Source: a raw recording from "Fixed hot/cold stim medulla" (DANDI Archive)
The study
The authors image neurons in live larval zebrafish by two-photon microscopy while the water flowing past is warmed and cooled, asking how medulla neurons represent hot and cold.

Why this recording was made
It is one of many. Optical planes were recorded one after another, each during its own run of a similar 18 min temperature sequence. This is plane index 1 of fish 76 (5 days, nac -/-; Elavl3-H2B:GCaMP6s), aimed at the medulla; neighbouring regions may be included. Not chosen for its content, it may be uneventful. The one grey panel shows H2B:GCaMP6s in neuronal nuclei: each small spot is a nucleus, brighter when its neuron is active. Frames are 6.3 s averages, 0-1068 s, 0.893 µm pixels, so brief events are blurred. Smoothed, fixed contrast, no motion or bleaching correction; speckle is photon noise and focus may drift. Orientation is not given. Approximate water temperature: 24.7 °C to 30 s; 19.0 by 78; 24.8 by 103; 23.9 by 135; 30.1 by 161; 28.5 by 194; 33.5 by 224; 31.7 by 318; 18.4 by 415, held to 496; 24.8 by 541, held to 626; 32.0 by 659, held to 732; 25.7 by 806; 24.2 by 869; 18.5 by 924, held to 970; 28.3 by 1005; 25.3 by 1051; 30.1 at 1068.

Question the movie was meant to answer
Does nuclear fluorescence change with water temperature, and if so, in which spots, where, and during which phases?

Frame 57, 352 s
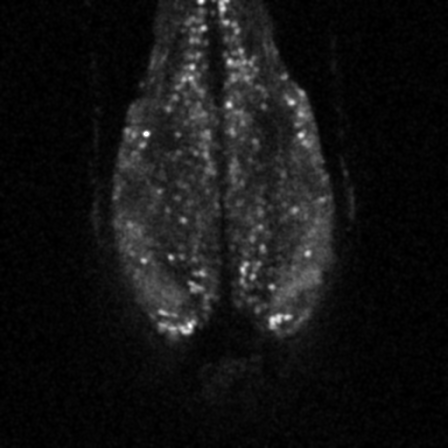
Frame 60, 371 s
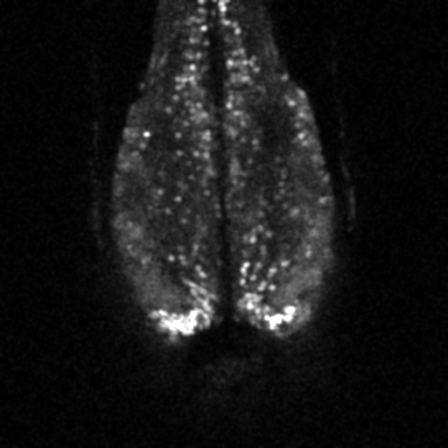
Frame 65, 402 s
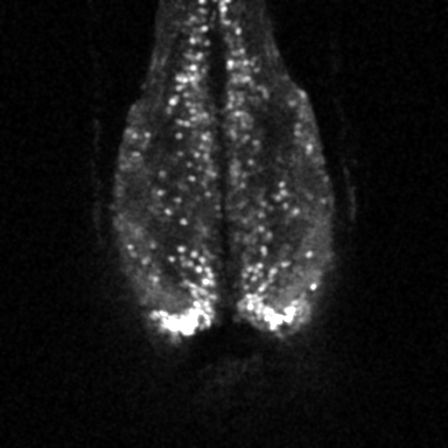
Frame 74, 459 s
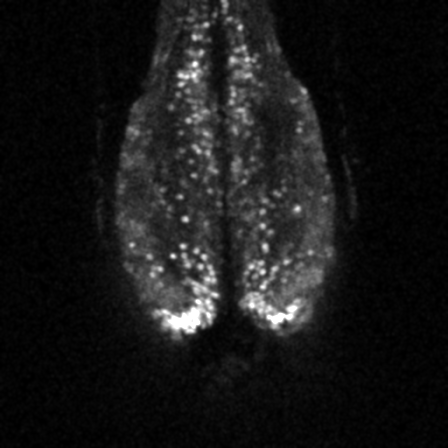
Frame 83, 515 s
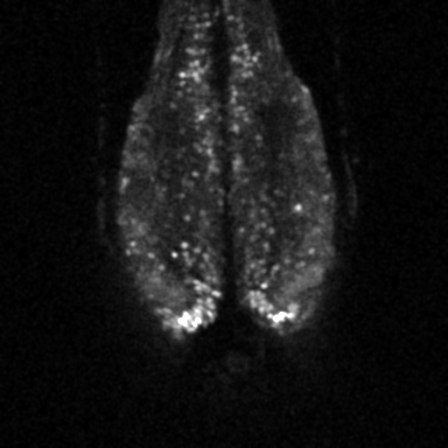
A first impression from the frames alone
Two cold groups dissociate in both directions depending on starting temperature. Seen: on cooling from heat (352-371 s and 823 s) the tips are bright while the cluster in the half with elongated profiles is largely weak. On cooling from about 24 °C (57 s and 911-917 s) the clusters are intense while the tips are only starting or nearly dark. The recruitment order therefore reverses between contexts. Inference: clusters report being actually cold, whereas tips report a drop from recent temperature. One shared cold input with two thresholds cannot easily give both orders. The depth differs slightly between these epochs, which is the main alternative.

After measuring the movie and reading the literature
Two cold-responsive cell groups swap activation order
In one plane of one zebrafish larva's hindbrain, one cell group (the tips) lit before its neighbour when water was cooled from 32 °C but after it when water was cooled from 24 °C; each contrast rests on single runs, and whether the cells sense a drop from recent warmth was not tested.

What is missing comes first. The coolings were never shuffled or matched in rate, there is no depth marker, and no other opened movie shows this pair of cell groups. The result is a reversal of order in one plane of one fish; its cause is untested.

Cooling from about 32 °C lit the band tips first: 17 of 17 tip nuclei were on before 375 s, at a median near 27 °C, against 6 of 17 cluster nuclei. Cooling from 24 °C did the opposite: 14 of 17 cluster nuclei were on by 915 s, at 20-21 °C, against 3 of 17 tips, whose median was 18.5 °C. Tip onset was more than 3 °C warmer after heat in 16 of 16 testable cells, cluster onset in 2 of 14. One cold signal with two fixed thresholds cannot do this.

The reversal has limits. In the first cooling, clusters lead only slightly (P(tip earlier)=0.40), and in the 32 to 25.7 °C cooling 13 of 17 tips but also 7 of 17 cluster cells respond. The right cluster is thinly sampled and contains other cells active early. Using every cell in the cluster box weakens the order in the last cooling (P=0.37). Choosing cluster cells from a different single cooling, using half-maximum onset, or skipping registration keeps it.

Averaging into 6.3 s frames cannot produce differences of 26-40 s. Smoothing could mix neighbours, but the groups lie at least 26 µm apart. Clipping affects tip peaks, not onset. A single optical section could mislead if focus moved; weakly active structure is as similar between the opposite-order frames (0.87) as within one cooling (0.88), which argues against focus without excluding it. The whole-field events in planes 5 and 8 rise in one frame step; the tips build over about 25 s and end on rewarming.

Clusters behave roughly as if set by actual cold, reaching equal levels in both holds, although some respond in mild cooling and partial adaptation fits them better. That tips report a drop is weaker: from nearly equal starts, 8 of 16 tips differ in onset by more than 3 °C, they outlast a long cold hold, and an adapting threshold explains only about 63% of their variance. Rebound from heat, cooling rate and run-down fit too.

Three usable movies contain cold cells of both tendencies, graded and not significantly grouped. The nearest opened paper describes absolute and change-related temperature neurons in Drosophila. The order reversal in a fish hindbrain was not found in open papers; no source paper was found.

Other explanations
1. Focus shift, about 10%. For: registration drifts with temperature and hot frames differ. Against: weakly active structure in tips-only B frames correlates 0.87 with cluster-only D frames, about as well as tips-only with both-active frames inside B (0.88) or cluster-only with both-active inside D (0.91); C tips frames against D cluster-only 0.90. The measure does detect change: cold A against hot is 0.76. It is indirect and cannot see a small local tilt.

2. Pathological spreading event in the tips in B, about 10%. For: whole-field events in planes 5 and 8 of this fish, one starting at 333 s; tips rise 10.8-fold in 17/17 cells. Against: plane 5 rises from 10 to 90% in one frame step and fades in the cold (0.26 at 490 s); tips take 352-377 s and last until rewarming. B alone supplies the clear tips-first order, since C gives P=0.60, so this rival matters.

3. One cold signal with two fixed thresholds, under 5%: cannot give both orders.

4. Cooling rate (about 0.12, 0.14, 0.09, 0.10 °C/s in A-D), post-heat rebound, sensitisation by heat, or run-down across the recording: not excluded; together about as likely as drop coding.

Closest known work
Nearest opened: PMC10624821 (passages read), Drosophila. It describes 'thermometer' neurons scaling with absolute temperature with little adaptation beside fast-adapting neurons independent of it. Same: parallel absolute and change-related temperature signals. Differs: insect; no reversal of recruitment order by prior heat. 
PMC12151342 (passages read), larval zebrafish, same indicator line: self-generated against passive temperature fluctuation at 25-28 °C; nothing on cold groups of the medulla in the passages read.
PMC4843090 (opened, no match for the words sought): review of insect thermosensation.
PMC8374708, PMC9831669 (search entries only): mouse dorsal horn.
Mouse spinal work on relative cooling against absolute heat is recalled only; search a check did not return it.
Left as new: the order reversal between two neighbouring cell groups in a fish hindbrain, in one plane.

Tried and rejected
Regional 90th-percentile traces: agree but mix cells. All 24 cluster-box cells: order in D weakens to P=0.37, so the claim is kept to cold-responding cells. Selecting from one epoch only: reversal survives. Adapting-threshold model: too poor for tips. Classification by the 800-825 s response in other movies: noisy. Shift index in other movies: graded, no significant grouping. Spreading event: disfavoured by time course. Focus: disfavoured, not excluded. Anatomical names not settled, so none is given.

